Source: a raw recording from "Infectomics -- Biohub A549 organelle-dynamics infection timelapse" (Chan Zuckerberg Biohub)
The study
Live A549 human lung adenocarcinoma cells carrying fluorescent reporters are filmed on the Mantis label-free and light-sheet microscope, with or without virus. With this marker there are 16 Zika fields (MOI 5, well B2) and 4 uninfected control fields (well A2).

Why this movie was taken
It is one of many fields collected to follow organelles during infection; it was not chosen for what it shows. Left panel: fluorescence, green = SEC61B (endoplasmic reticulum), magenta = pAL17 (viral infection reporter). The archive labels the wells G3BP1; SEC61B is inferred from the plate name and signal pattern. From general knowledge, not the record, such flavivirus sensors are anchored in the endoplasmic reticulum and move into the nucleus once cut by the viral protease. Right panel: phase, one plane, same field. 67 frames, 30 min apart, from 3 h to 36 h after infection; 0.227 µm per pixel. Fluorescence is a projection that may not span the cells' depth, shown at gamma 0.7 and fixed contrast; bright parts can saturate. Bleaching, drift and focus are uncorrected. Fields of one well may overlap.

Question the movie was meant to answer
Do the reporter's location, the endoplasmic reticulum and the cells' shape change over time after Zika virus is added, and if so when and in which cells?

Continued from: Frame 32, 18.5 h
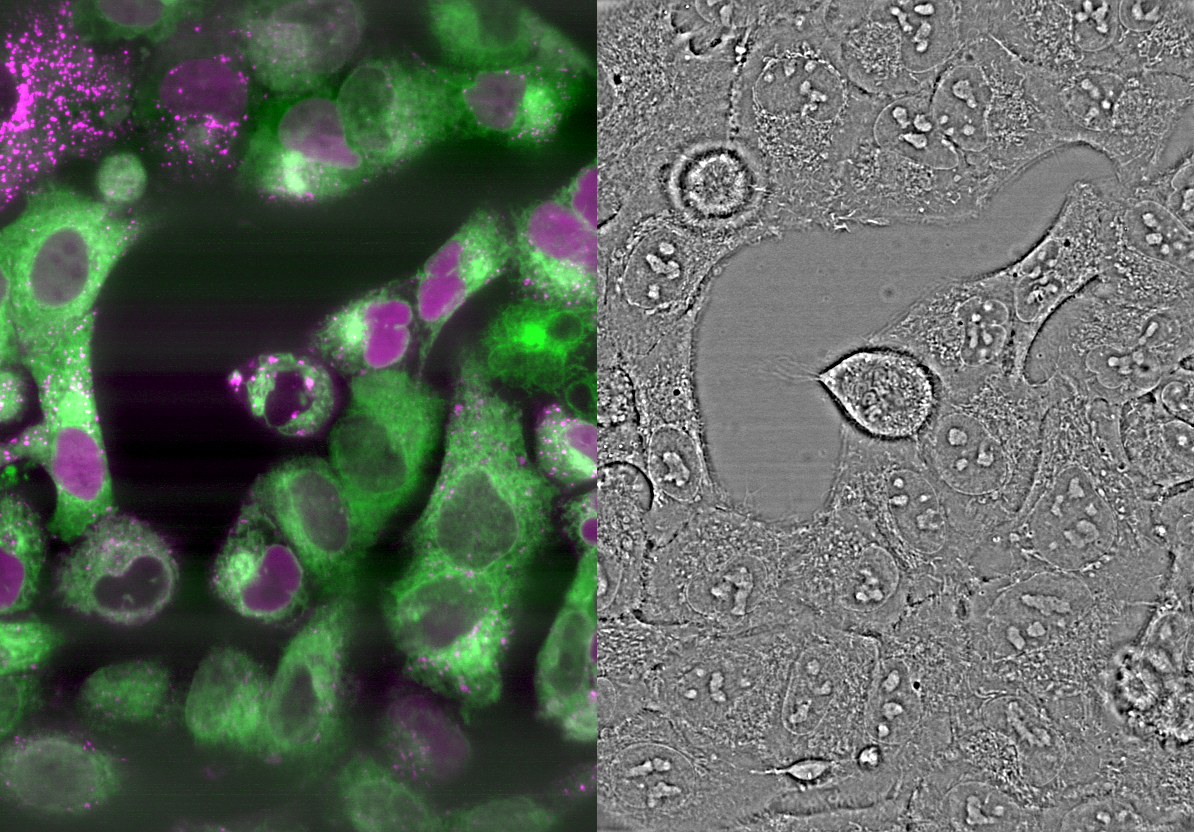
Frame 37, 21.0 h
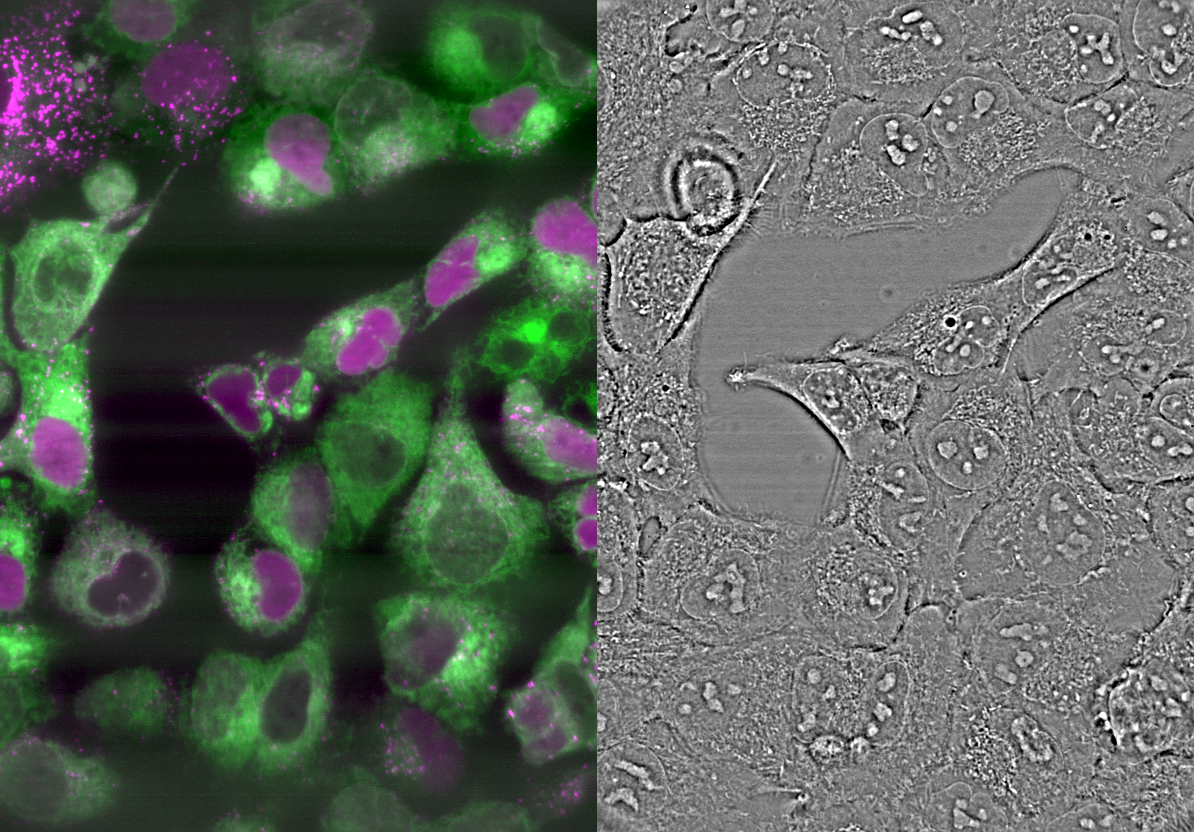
Division again dominates, but it does not report protease. The lower neighbour is spherical at 19.0 h, elongates and blebs in cytokinesis at 19.5 h, and has two daughters by 20.0 h. This normal pace suggests that its division machinery is intact. One daughter extends a protrusion into the gap as diffuse reporter refills both nuclei to about the mother's level, while reporter puncta cluster mainly on their facing sides. The upper cell on the gap's left border then enters mitosis: between 20.5 and 21.0 h its nuclear reporter disperses, ER enters the nuclear region and its edge withdraws, leaving a thin spike.

The probable protease-positive cell on the lower border keeps filling beside its dense ER, reaching nearly half again its 18.5 h level and about twice its early one, while its left neighbour stays dim. The two upper-group candidates also continue to rise, favouring sustained accumulation over focus flicker. However, one daughter of the upper central neighbour loosens its compact ER knot by 20.5–21.0 h while its nucleus stays reporter-rich, so such knots can be reversible. The first mitotic cell remains undivided.

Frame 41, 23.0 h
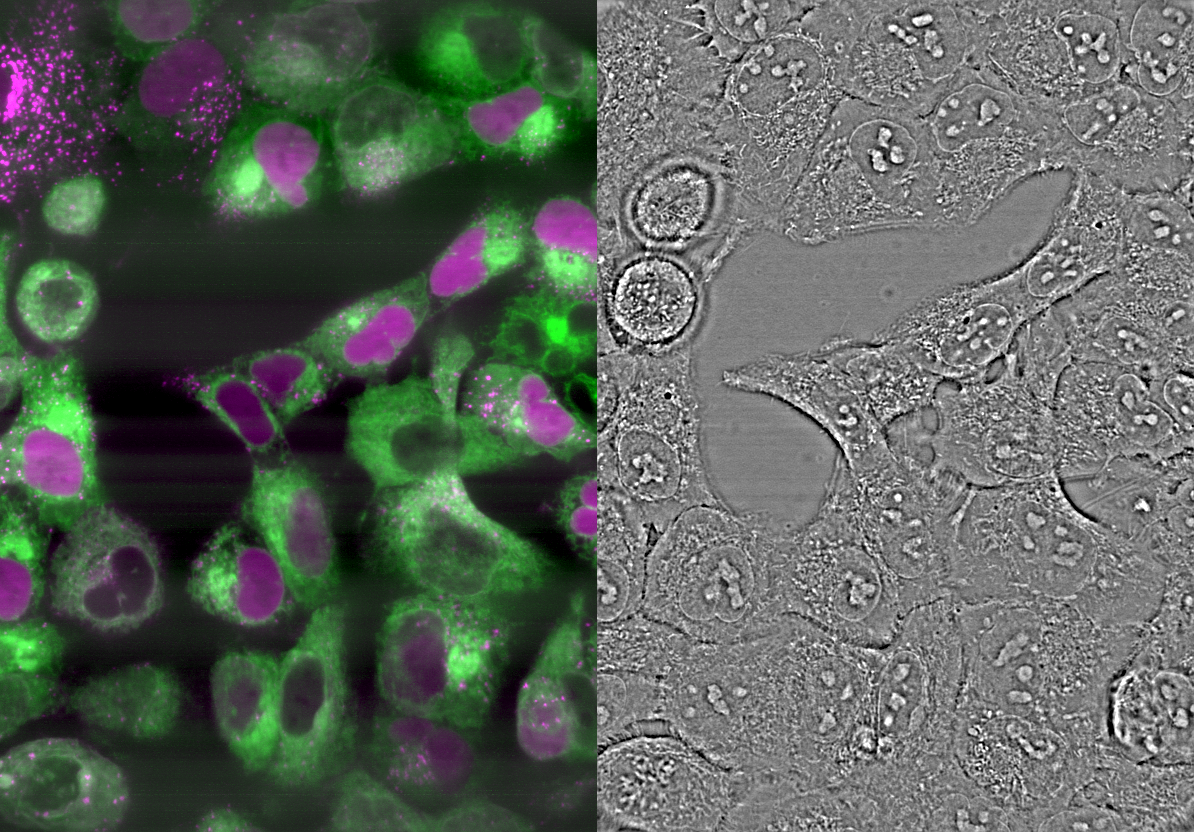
The monolayer is loosening while division continues, and reporter accumulation stays slow. The upper cell on the gap's left border completes mitotic rounding by 21.5 h. Its ER encircles a clear zone that is smaller by 23.0 h, yet no furrow appears, so it is already slower than the lower neighbour was. A large cell near the bottom left follows, rounding by 23.0 h as its smooth nuclear rim gives way to ER inside the nuclear region.

The lower neighbour's daughters smooth their nuclei and spread ER around them. Their diffuse nuclear reporter stays roughly steady, suggesting that re-import has levelled off, while puncta move into the protrusion, perhaps along microtubules. Beside them, a SEC61B-rich cell pulls away and opens small gaps; its blurred nuclear edge could mean early mitosis or overlap with its neighbour.

The cell pressed against the probable positive cell now shows a nucleus distinctly richer in reporter than in SEC61B. Its rise is small and partly reflects ER moving off the nucleus, so it is only a tentative candidate. A lower-right cell gathers ER into a denser knot without a clear nuclear rise. The probable positive cell keeps its signal, and the first mitotic cell remains undivided.

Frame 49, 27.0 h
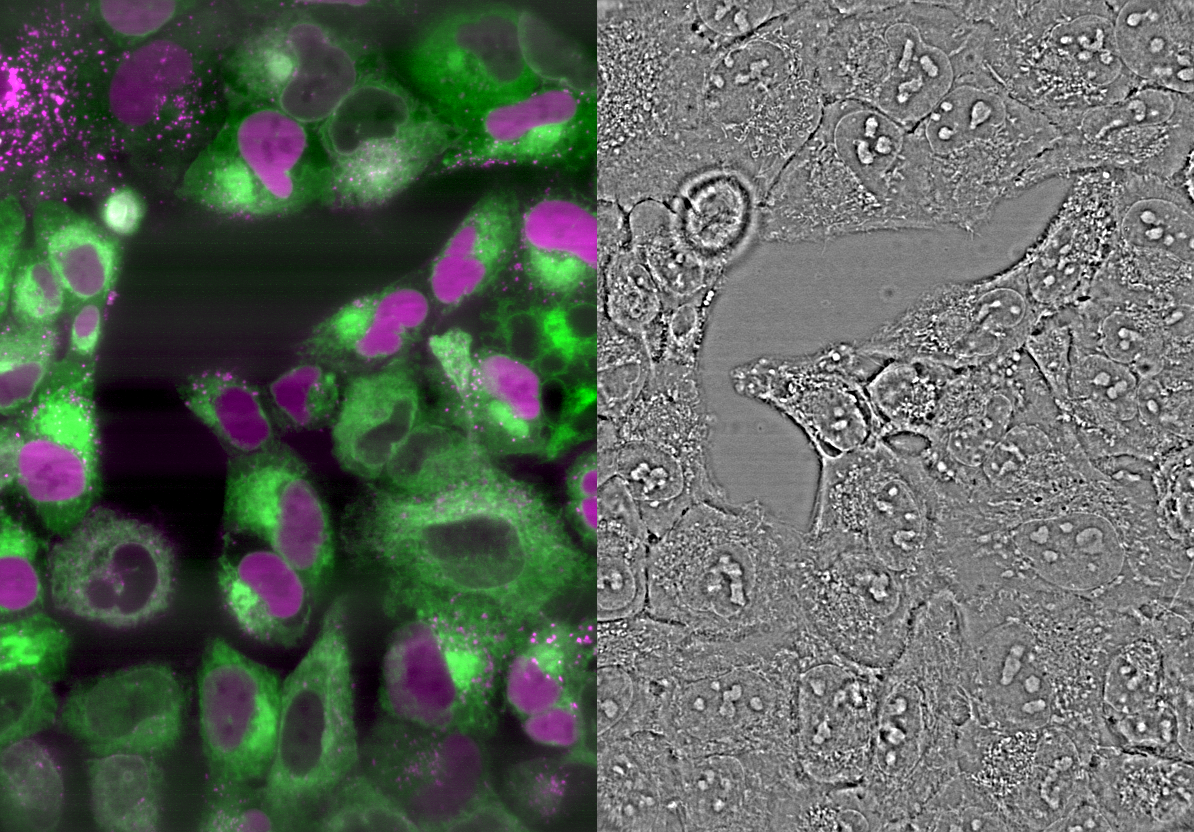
Most of the dramatic shape change is still division. The SEC61B-rich cell with the blurred nuclear edge was indeed entering mitosis: it is round by 23.5 h, splits by 25.0 h and respreads with nearly reporter-free nuclei. The large bottom-left cell also divides, by 24.5 h. The delayed left-border cell blebs and divides by about 25.0 h, leaving three unequal reporter-filled nuclear bodies by 27.0 h, possibly through multipolar division or missegregation.

The first mitotic cell's ER collapses from 25.0 h into a small dense ball, which makes death after long mitotic arrest likely; nothing ties it to virus.

The cell pressed against the probable protease-positive cell keeps gaining nuclear reporter without dividing, and its steady rise makes cleavage more likely. The lower-right cell begins a modest nuclear rise only about 2 h after its ER knot became dense, another case of ER condensation coming first. The lower-left cell with the lobed nucleus stays dim. One daughter of the lower neighbour compacts by 26.5–27.0 h but retains its nuclear reporter, so it is contracting or stressed rather than in open mitosis.

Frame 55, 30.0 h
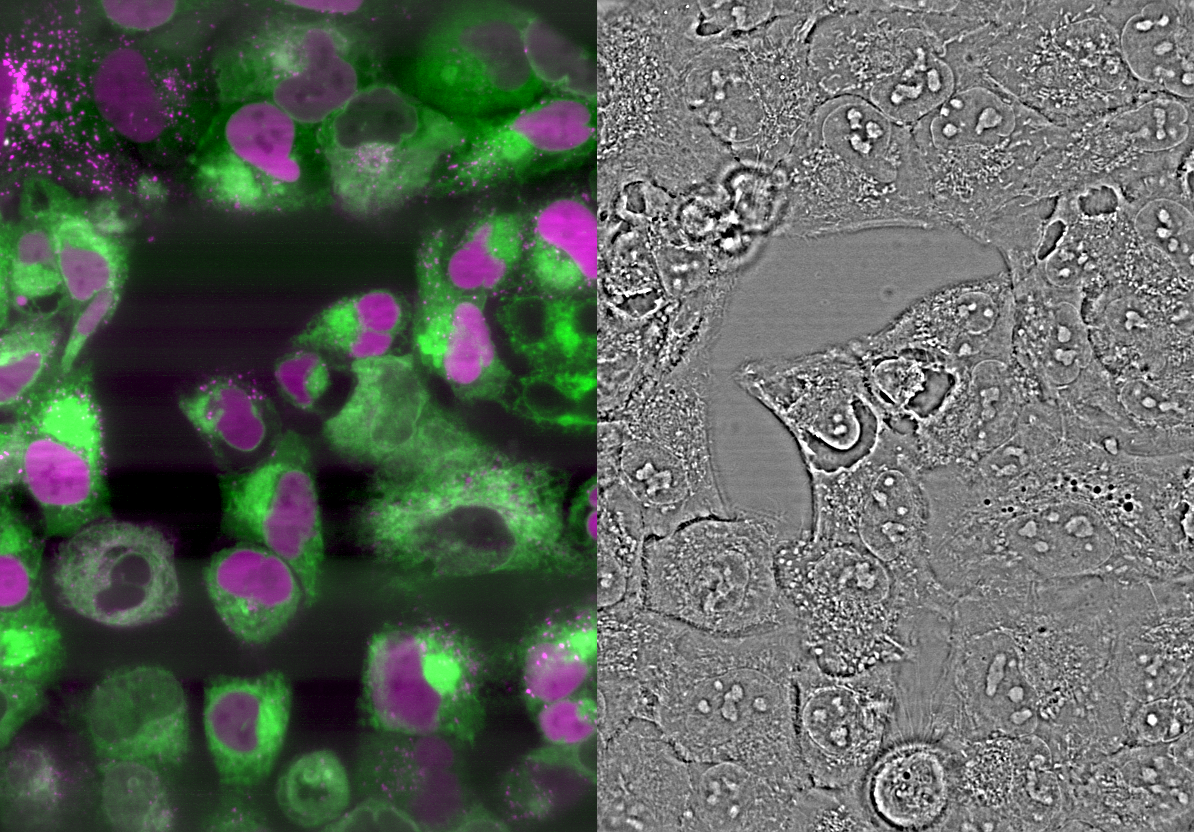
Cell death and mitosis now run alongside slow reporter accumulation. The first mitotic cell's dense SEC61B ball fades abruptly by 28.0 h, while its body stays round until it breaks into fragments at 29.5-30.0 h. It probably lost membrane integrity before fragmenting, which supports death after failed mitosis. The spindle-shaped cell near the bottom retracts its process and is round by 28.5 h, with ER around a clear zone: mitotic entry, still undivided.

Both daughters of the lower neighbour are now compact, and a crescent-shaped clear space widens beside one nucleus. A faint arc of SEC61B, apparently continuous with the same cell, runs along the outer side of the crescent, so it is probably a swollen vacuole inside the cell; a cleft between neighbours is not excluded. In other work, Zika induces paraptosis-like vacuoles in neural progenitors (PMC9555206).

One upper-group nucleus fills modestly without division, a further cleavage candidate. The lower-right candidate's nucleus brightens further as its ER knot tightens, whereas the probable positive cell's knot disperses while its nucleus stays reporter-rich. ER clustering and nuclear reporter are therefore not tightly coupled. The large flat cell withdraws its long process and gains dark droplets, perhaps lipid, but its nucleus stays dim.

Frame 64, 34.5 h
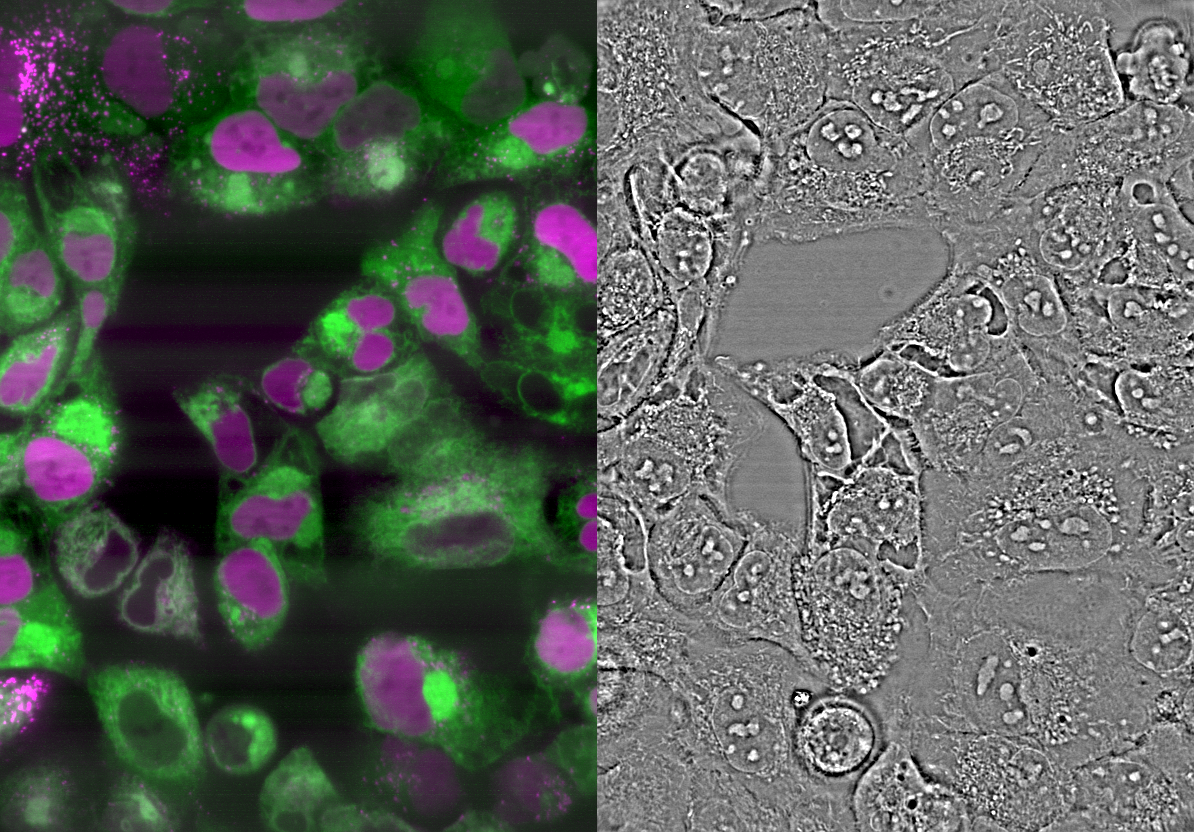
Mitosis varies in pace, and slowness does not follow nuclear reporter. The lower-left cell with the lobed nucleus, which is dim, rounds by 31.0 h, its ER wrapping the clear zone in layers, and has two daughters by 32.0 h. These respread with nearly reporter-free nuclei. The spindle-shaped cell, also dim, stays round until it blebs at about 33.0 h, nearly 5 h after entry, and respreads by 34.5 h; no sister is evident at the field edge.

Beside it, a cell with moderate nuclear reporter rounds between 31.0 and 31.5 h and loses that signal abruptly, so its envelope probably opened. It stays round through 34.5 h with ER clumped on one side and no furrow: either mitotic delay or early death. In the upper group's right corner, another cell is round and blebbing at 34.5 h, with nuclear reporter gone, probably dying or in cytokinesis.

The clear space beside the lower neighbour's daughter enlarges, and by 34.5 h it adjoins others separated by thin strands containing SEC61B. Burst vacuoles or clefts between shrinking cells could both leave this pattern. Established candidates keep their nuclear reporter, and one upper-group cell compacts its ER into a knot while its nucleus stays relatively dim.

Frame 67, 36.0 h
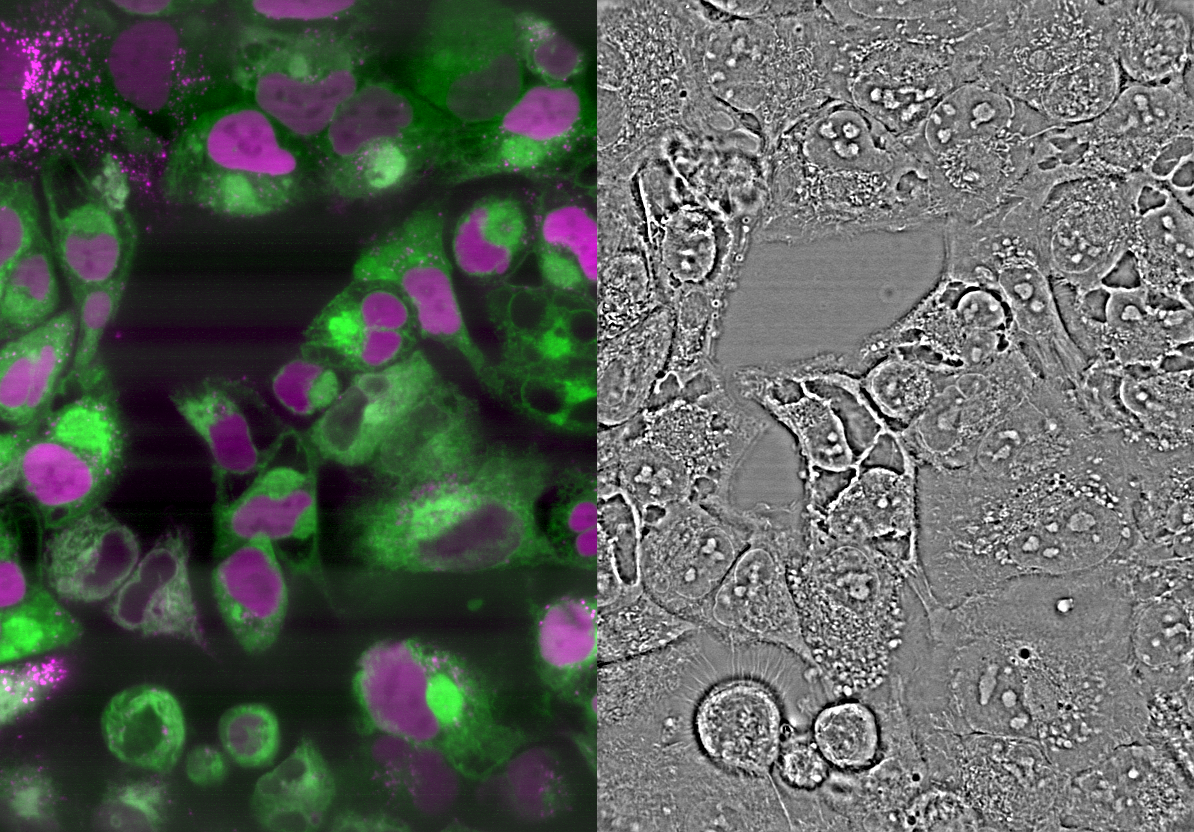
The two cells changing most are dividing, and the evidence now favours mitotic delay over early death in the stalled round cell. After about 4 h it splits by 35.5 h into two unequal bodies, and by 36.0 h SEC61B rings the larger one's centre, where reporter is returning. This looks like an envelope re-forming after asymmetric division, though fragmentation is not excluded. Beside it, a cell with a dim nucleus folds its nuclear envelope inward at 35.0 h, loses the rim by 35.5 h and is round on retraction fibres by 36.0 h: mitotic entry at a normal pace.

The blebbing cell in the upper group's right corner respreads with reporter back in its nucleus, so it was probably leaving mitosis rather than dying. The blebbed bodies at the gap's upper left border lie where the first mitotic cell fragmented, so they are probably its remains rather than a new death.

Established candidates keep their nuclear reporter and most ER knots persist. Uninfected fields filmed in parallel show no comparable nuclear filling over the same hours, even in cells that divide, which makes accumulation here probably a sign of viral protease.

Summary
These A549 cells carry SEC61B in an ER continuous with the nuclear envelope, and pAL17 should enter the nucleus once a viral protease cuts it. Through 12 h, crawling and division caused most changes. Open mitosis dispersed nuclear reporter and daughters re-imported it, so early nuclear signal could not reveal infection. From about 13-15 h, some nuclei filled gradually; the clearest non-dividing example, on the gap's lower border, rose from about 16 h, doubled its early level by 21 h and kept rising to 30 h. Some daughters exceeded their mothers' level, beyond what re-import explains. More candidates appeared after 23 h, and by 36 h many nuclei were reporter-rich, often beside dense SEC61B. ER patches often came first but sometimes dispersed. Division continued to the end. One cell rounded at 5–5.5 h, never visibly divided, probably died by 28 h and fragmented by 30 h. From about 27 h, clear spaces opened around compact central cells, while large flat cells stayed dim.

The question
Yes for the reporter and ER, in a subset of cells. Reporter accumulates in nuclei gradually and asynchronously from about 13-15 h: compare 8.5, 18.5, 27.0 and 36.0 h in the lower-border cell, the lower cell on the gap's left border, the upper central neighbour's daughters and upper-group cells. Filled nuclei rise from almost none at 8-12 h to about 15 per frame by 33–36 h, and similarly in a second infected field, while three uninfected fields stay near zero, although their cells also divide. Compact SEC61B patches persist here but fade in uninfected fields. Timing fits other work: perinuclear ER compartments and Zika RNA rise from 16 h in HeLa cells (PMC10754076), and a similar dengue reporter enters nuclei from about 8 h (PMC9640912). Rounding mostly reflects mitosis; late clear spaces recur in the second infected field but were not seen in uninfected cells. Protease activity is therefore probable, but only one well per condition was compared and cleavage was not measured. The lower neighbour and its daughters never rise above baseline, so silent infection remains possible.

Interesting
1. Mitosis varies widely. Several cells divide within 1–2 h, three take about 4–5 h and one never divides in over 20 h. A dim cell was among the slow ones, and an uninfected cell stayed round from 32 h to the end, so delay alone does not indicate virus. Zika can cause multipolar spindles in other cells (PMC5303270), but light stress or A549 chromosome instability could contribute. Compare many mitotic durations with chromosomes labelled.

2. ER condensation can precede nuclear reporter: by about 4 h in an upper-group cell (12.0 versus 16 h), and by about 2 h in the lower-right cell (23 versus 25 h). Replication membranes may become visible before enough reporter is cut, or centrosomal ER may simply be common. Confidence is moderate. Stain for double-stranded RNA, NS3 and centrosomes; Zika ER compartments persist without microtubules (PMC10754076), so depolymerisation should separate these ideas.

3. Clear spaces hug nuclei from 28 h, one bordered by a faint SEC61B arc. They could be swollen vacuoles or clefts between shrinking cells. The spaces are clear, their nature uncertain. Label plasma membrane and ER lumen, and follow with electron microscopy. By contrast, reporter puncta thin out equally in uninfected fields, so their loss is not a sign of infection.

